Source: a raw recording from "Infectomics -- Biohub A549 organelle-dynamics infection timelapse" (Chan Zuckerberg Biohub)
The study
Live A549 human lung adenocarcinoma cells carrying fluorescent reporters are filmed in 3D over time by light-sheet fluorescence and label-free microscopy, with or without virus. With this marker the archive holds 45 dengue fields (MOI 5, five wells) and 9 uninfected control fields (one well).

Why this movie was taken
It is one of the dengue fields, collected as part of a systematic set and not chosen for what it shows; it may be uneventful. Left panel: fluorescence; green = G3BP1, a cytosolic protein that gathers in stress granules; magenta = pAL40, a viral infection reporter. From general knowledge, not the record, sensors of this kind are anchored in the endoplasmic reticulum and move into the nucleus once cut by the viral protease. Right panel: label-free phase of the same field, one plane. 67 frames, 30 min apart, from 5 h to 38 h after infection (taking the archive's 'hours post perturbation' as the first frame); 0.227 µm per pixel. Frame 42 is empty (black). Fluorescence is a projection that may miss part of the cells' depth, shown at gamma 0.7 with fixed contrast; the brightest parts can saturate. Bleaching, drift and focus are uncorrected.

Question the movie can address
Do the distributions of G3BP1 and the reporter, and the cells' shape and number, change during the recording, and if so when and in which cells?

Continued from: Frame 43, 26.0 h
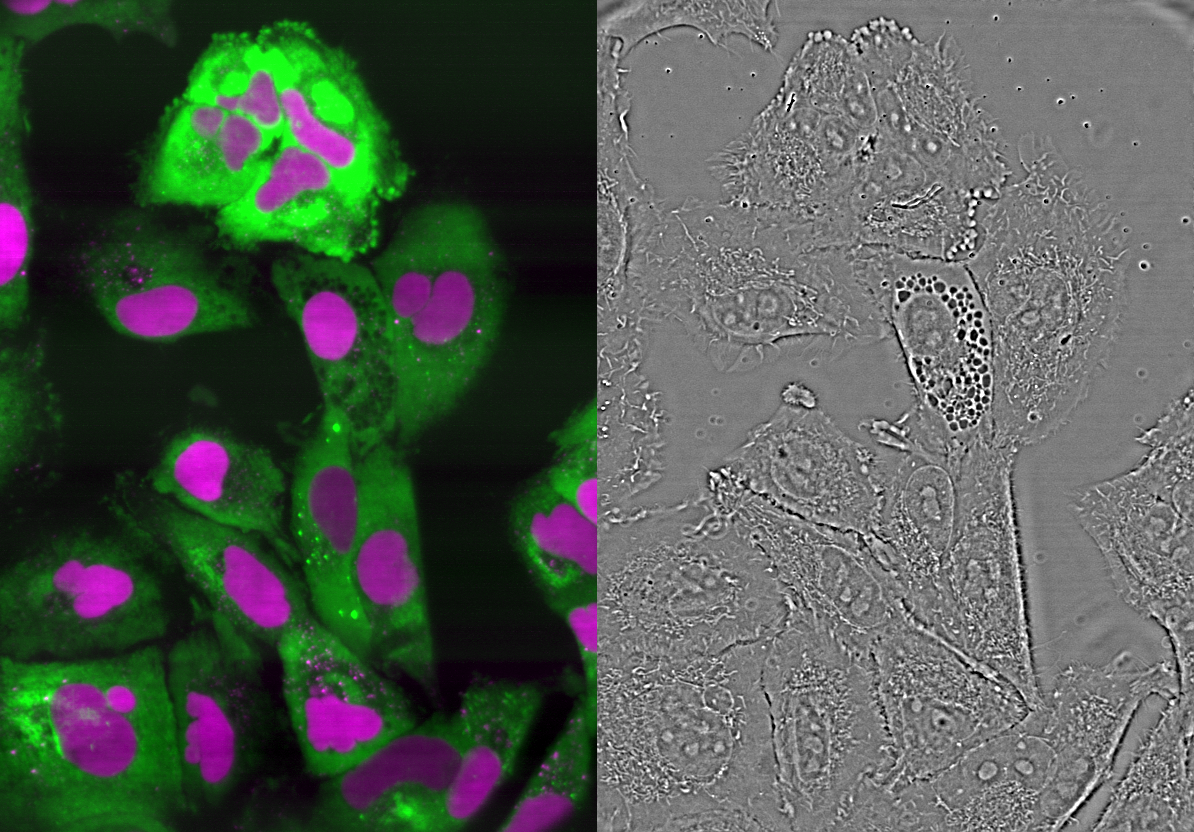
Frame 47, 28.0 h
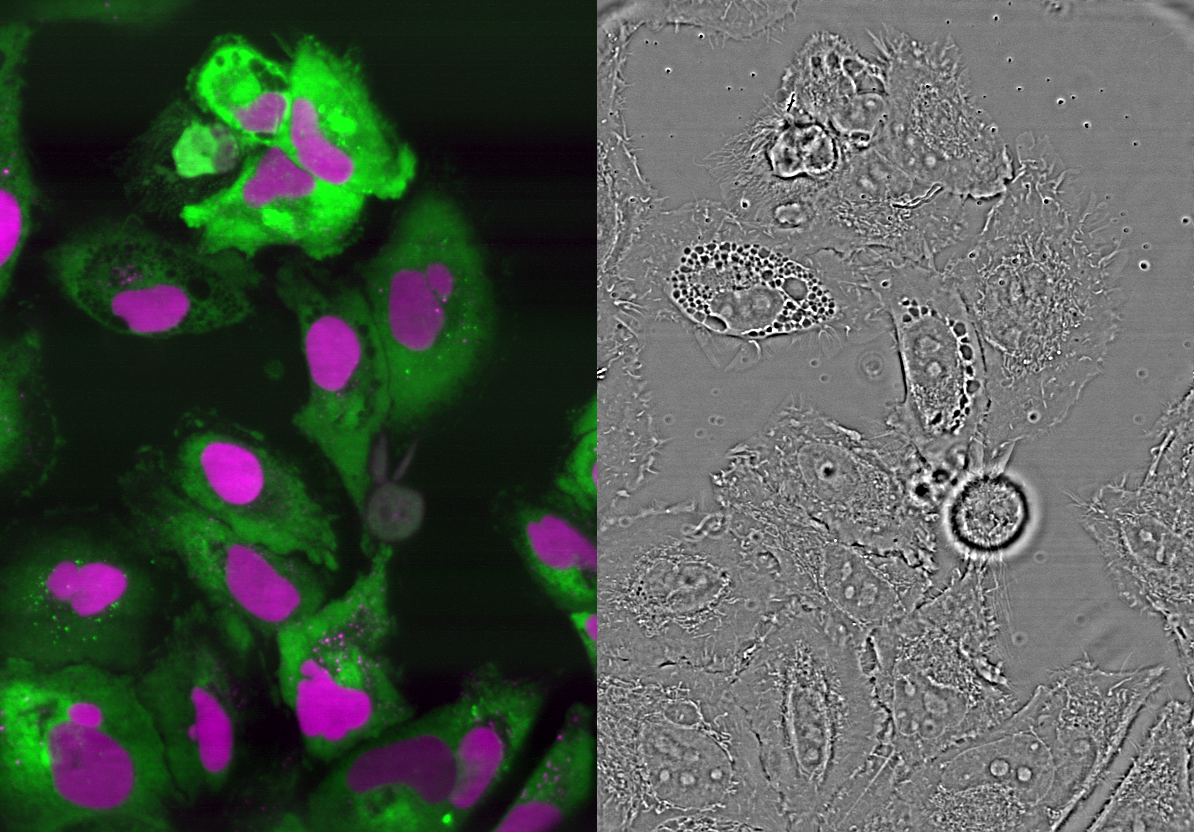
Cell death has begun, in two cells within about an hour. The left central cell, which held stress granules from 24.5 h, collapses by 26.5 h into a cluster of blebs, most consistent with apoptosis. The leftmost bright upper cell, without clear granules, shrinks onto retraction fibres by 27.5 h and its nuclear pAL40 fades. Granules are therefore not required for death.

The granule-free central neighbour behaves differently. It is still spread at 26.5 h, pulls into a smooth teardrop by 27.0 h and is a sphere from 27.5 h, with pAL40 no longer confined to a nucleus. A smooth round outline without blebs and evenly mixed sensor fits mitotic rounding better than death. Its dimness may come from incomplete projection of a tall cell, but no daughters have appeared yet, so the outcome is open.

Vacuolation spreads gradually to the upper-left cell from 26.5 h, and the topmost of the bright cells develops large vacuoles around its nucleus and margin from 27.5 h. The first vacuolated cell meanwhile loses many compartments by 28.0 h and stays spread. That partial reversal weakens my link between vacuolation and imminent death. Small G3BP1 foci, probably stress granules, also reappear around the lobed left-hand nucleus by 27.0 h.

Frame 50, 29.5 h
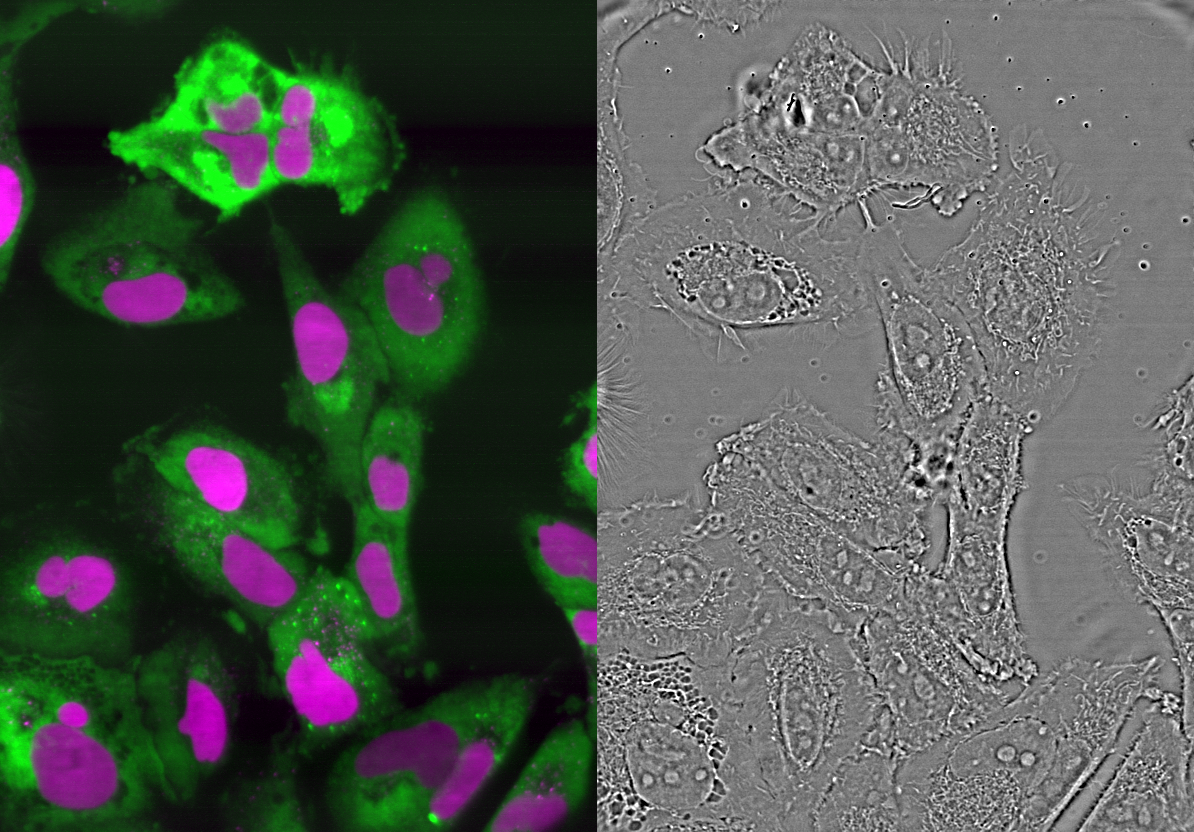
The rounded central cell completes mitosis, showing that a long-infected cell can still divide. The sphere gives way by 28.5 h to two daughters, each with a nucleus already enriched in pAL40, and both flatten and brighten by 29.5 h. It stayed contracted from 27.0 to 28.0 h, whereas most earlier divisions showed a single rounded frame. Slower mitosis is possible, though this is one cell. The shrunken leftmost bright cell instead dies: its G3BP1 fades and only fragments remain by 29.0 h, as its neighbour spreads into the space.

Vacuolation proves reversible. The first vacuolated cell has cleared nearly all its compartments by 28.5 h and then gathers G3BP1 beside its nucleus by 29.0 h. The upper-left cell's vacuoles shrink by 29.5 h, while the topmost bright cell keeps its own and the large lower-left cell starts filling from 29.0 h. Vacuoles that resolve and recur in different cells suggest a transient imbalance in membrane or fluid traffic, though their origin remains unknown.

Distinct G3BP1 foci, probably stress granules, form by 29.0 h in the strongly pAL40-positive cell beneath the new daughters.

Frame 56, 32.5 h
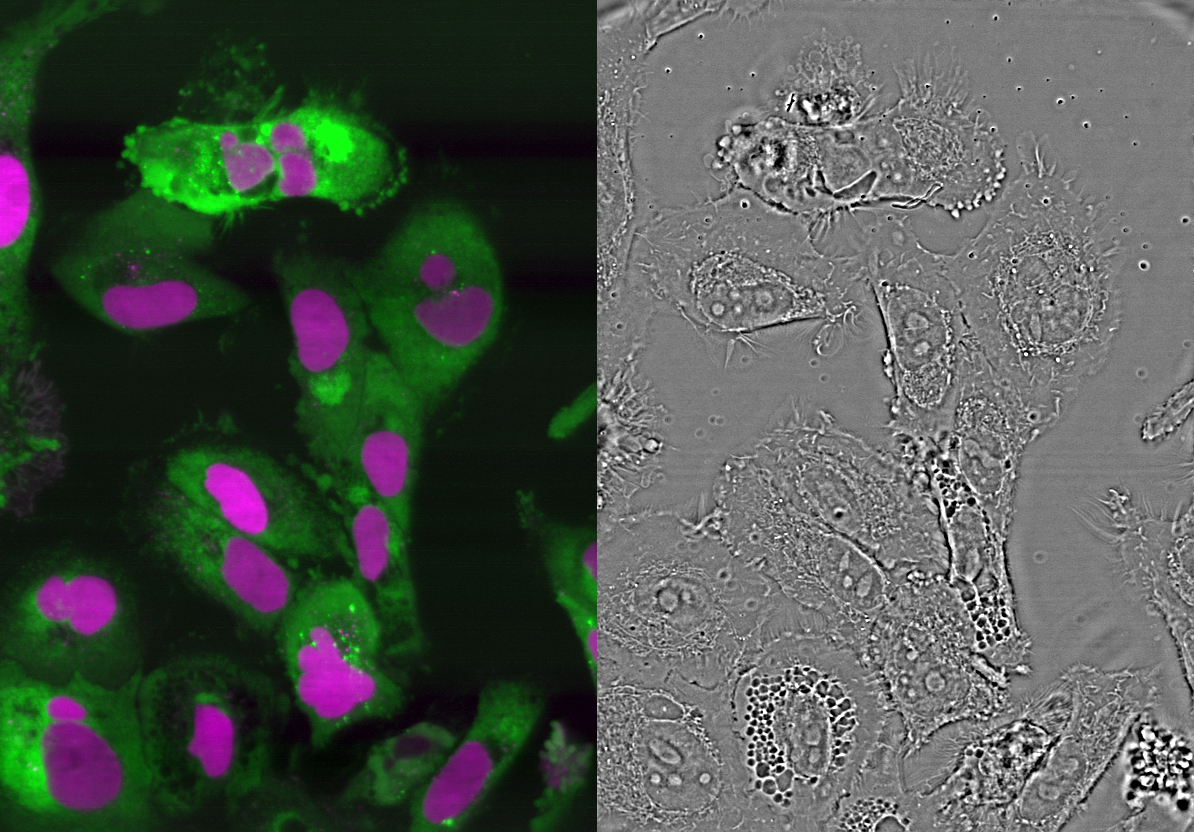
Death now follows different preceding states. The topmost cell of the bright group, vacuolated since 27.5 h, contracts onto retraction fibres at 30.5 h, becomes a swollen body whose nucleus loses pAL40 at 31.0 h, and is reduced to scattered remnants by 32.0 h. The cell with the dim, kidney-shaped nucleus, which first formed granules at 22.0 h, carries many G3BP1 foci again from 30.5 to 31.5 h, then shrinks at 32.0 h and loses nuclear pAL40. At the lower-right corner a third cell collapses into blebs by 32.5 h. No daughters appear, so membrane failure is likelier than mitosis.

Vacuolation still usually resolves: the upper-left cell clears by 30.0 h and the large lower-left cell by 32.5 h, both staying spread. The left cell of the bright pair fills with vacuoles at 31.0 h and has lost most by 32.5 h. Vacuolation also begins around 30.5 to 31.0 h in the two recent right-hand daughters, clearing in the upper but not the lower, and in the cell with the narrow nucleus. Vacuoles therefore suggest stress rather than commitment to death.

Granules appear soon after clearing in two cells: the upper-left one shows foci by 31.5 h and the left bright one by 32.5 h. The cell beneath the daughters keeps its granules for over three hours and survives.

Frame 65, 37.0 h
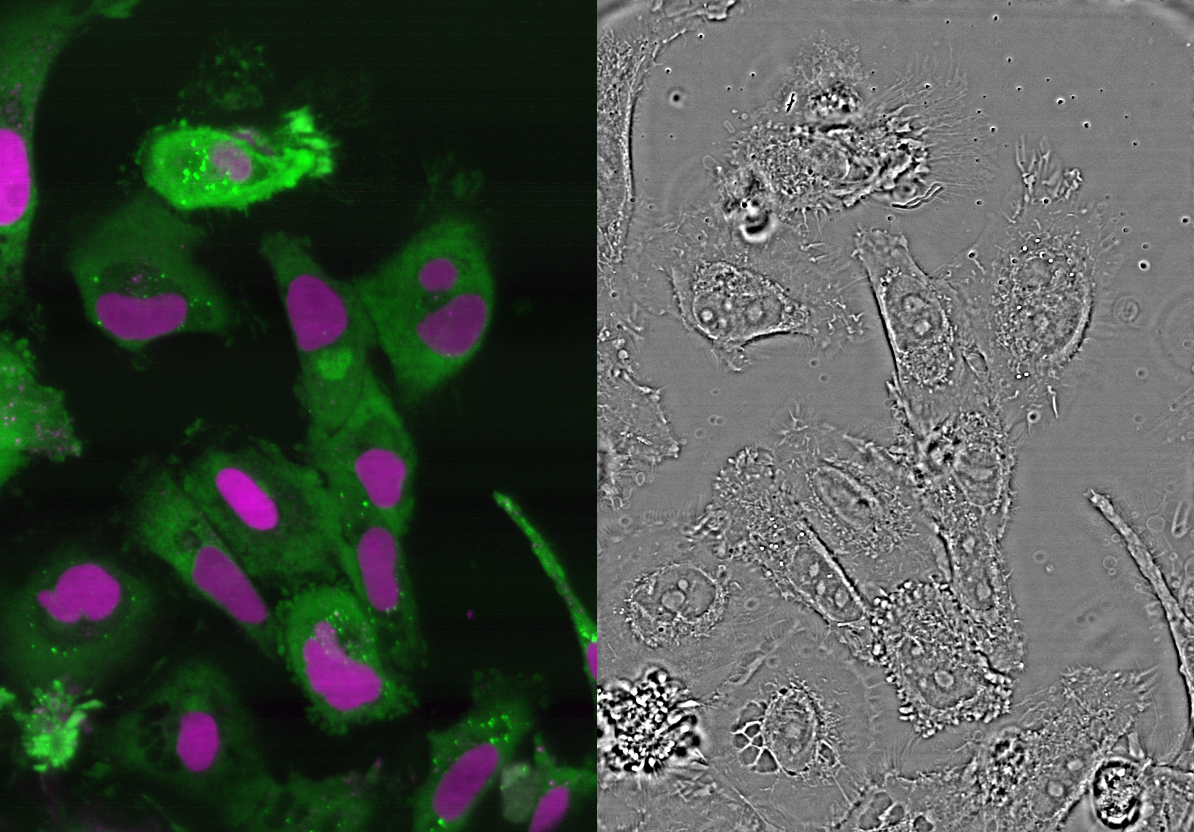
Stress-granule assembly now spreads to more cells, several of them recently cleared of vacuoles, and two more cells probably die. The large lower-left cell, which lost its vacuoles by 32.5 h, forms scattered G3BP1 foci from 33.0 h. It contracts onto radiating fibres at 36.0 h and soon afterwards is a cluster of blebs without nuclear pAL40, as in apoptosis. Clearing vacuoles was therefore not lasting rescue.

The cell with the lobed left-hand nucleus fills with vacuoles at 33.0 h, clears them by 35.5 h and carries foci again by 37.0 h. Vacuoles in the lower right-hand daughter become fewer and larger by 34.0 h, suggesting fusion before emptying, and foci follow by 36.0 h as they clear. Perhaps the same disturbance first swells membranes and then stalls translation, but the movie shows only the order. The narrow-nucleus cell clears only partly.

In the bright pair, the right cell collapses between 36.5 and 37.0 h, its two-lobed nucleus gone and G3BP1 left in fragments. Its neighbour accumulates more foci from 33.0 h, then shrinks with a smaller, fainter nucleus, and may follow.

The cell below the pair keeps the few foci it already had, and the lower-right cell gains them by 35.5 h; both stay spread. Foci therefore do not dictate immediate death. Perhaps dengue's reported restraint on granules (PMC8857493) weakens as viral load rises.

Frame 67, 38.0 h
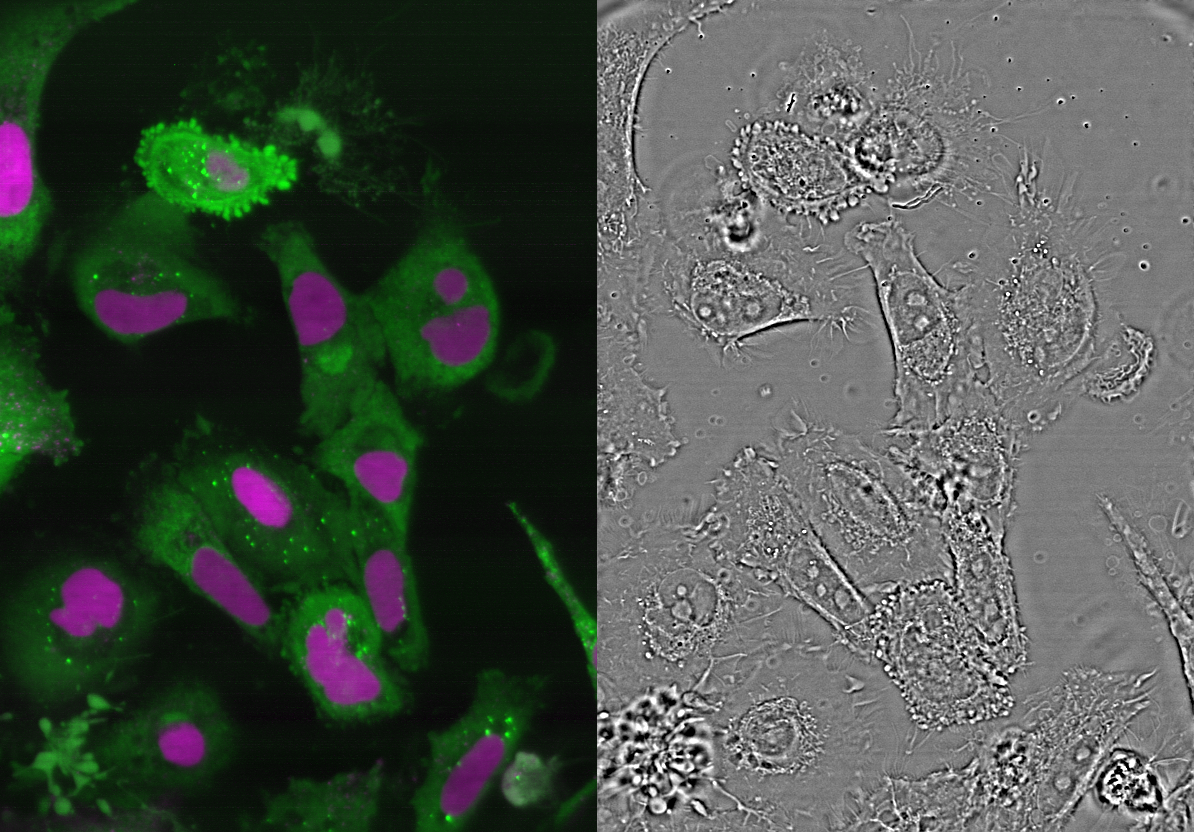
Stress-granule assembly reaches another cell in the last half hour. The central cell with the brightest pAL40 nucleus has mostly smooth G3BP1 at 37.0 and 37.5 h, then many scattered foci at 38.0 h while still spread. Long, strong reporter entry therefore does not permanently prevent condensation.

The surviving cell of the bright pair has not died as I suggested it might: by 37.5 h small blebs stud its margin, suggesting cortical contraction, but it keeps its foci and a faint nucleus. Its collapsed partner's G3BP1 fades to rounded remnants, and the dead lower-left cell's blebs spread out on stalks.

The narrow-nucleus cell loses its large vacuoles between 37.0 and 37.5 h; its nucleus then becomes smaller and rounder, so clearance may not mean recovery.

Overall, pAL40 entry from about 9 to 10 h preceded most granules, vacuoles and deaths. Three uninfected fields from one well, filmed on the same schedule, keep pAL40 out of nearly all nuclei, show few G3BP1 foci and no such foamy vacuolation, and become more crowded. Dengue is therefore the likeliest cause of the overall change, although no single granule, vacuole or death can be assigned to it.

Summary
In these dengue-exposed A549 cells, pAL40 probably reports viral protease NS2B-NS3, which frees its fluorescent part to enter the nucleus. Nuclear pAL40 rose from about 9-10 h in some cells, then spread cell by cell. Three uninfected fields kept nearly all nuclei dark. Strongly positive cells kept crawling and dividing. At mitosis the freed sensor mixed with the cytoplasm, then re-entered daughter nuclei within about an hour, mostly as inherited protein.

G3BP1 condenses when translation stalls. It stayed diffuse at first, apart from one cell whose granules formed at 11.5 h and dissolved as it entered mitosis at 13.0 h. Foci returned at 21.0-22.0 h in scattered cells, sometimes for only an hour, and became commoner from 33.0 h. Vacuoles filled several cells between 26.0 and 37.5 h, often clearing again. Nine clear divisions and one probable one occurred, all but one before 21.5 h, and about seven probable deaths from 26.5 h. Granules and vacuoles each preceded some deaths, but cells with either also survived, so cells took different routes through what is probably infection stress.

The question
Yes, all four change. pAL40 moves from perinuclear puncta at 5.0 h to most nuclei by 13.5 h, and G3BP1 forms foci in individual cells at 11.5-12.5, 21.0-25.0 and 27.0-38.0 h. Cell shape changes through mitotic rounding, vacuolation (from 26.0 h) and blebbing collapse (26.5-37.0 h). Divisions add cells early and deaths remove them late; movement across the field's edges prevents an exact count. Nuclear pAL40 usually precedes granules, yet its level does not predict which cells form them: granules arose in both dim and bright nuclei. Two other dengue fields also gained bright nuclei and late foci, and the controls did not, so dengue is the likely cause of the population change. The controls come from one well, there is no independent viral marker, and single-plane phase, incomplete projection and bleaching limit weak changes.

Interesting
1. Vacuolation is often reversible, and granules tend to follow it. Five cells showed G3BP1 foci within about two hours of losing most vacuoles, but the first vacuolated cell showed only a perinuclear G3BP1 mass, and the topmost bright cell died about three hours after vacuoles appeared. Zika is reported to swell ER into vacuoles (PMC6971992), but endolysosomes are possible here. I am confident of the clearing, less of the coupling, and not of the origin. ER and LAMP1 markers, PIKfyve perturbation and a translation reporter would test it.

2. A stress-granule cell dissolved its foci before rounding, and its daughters stayed smooth for many hours, though one carried foci by 35.5 h. DYRK3, reported to promote stress-granule disassembly and to act on other condensates at mitotic entry (PMC8097338), may override condensation. The stress may simply have passed, as another cell lost its foci within an hour without dividing. Inducing granules with arsenite in synchronised cells, with or without a DYRK3 inhibitor, would separate these.

3. Perinuclear pAL40 puncta become sparse. Their density fell about fivefold here and three- to fivefold in two other dengue fields, but also about 1.5- to 2.4-fold in uninfected fields. Bleaching or turnover therefore explains part of the loss, and cleavage may explain the excess. A protease-resistant sensor and a dengue protease inhibitor would test this.

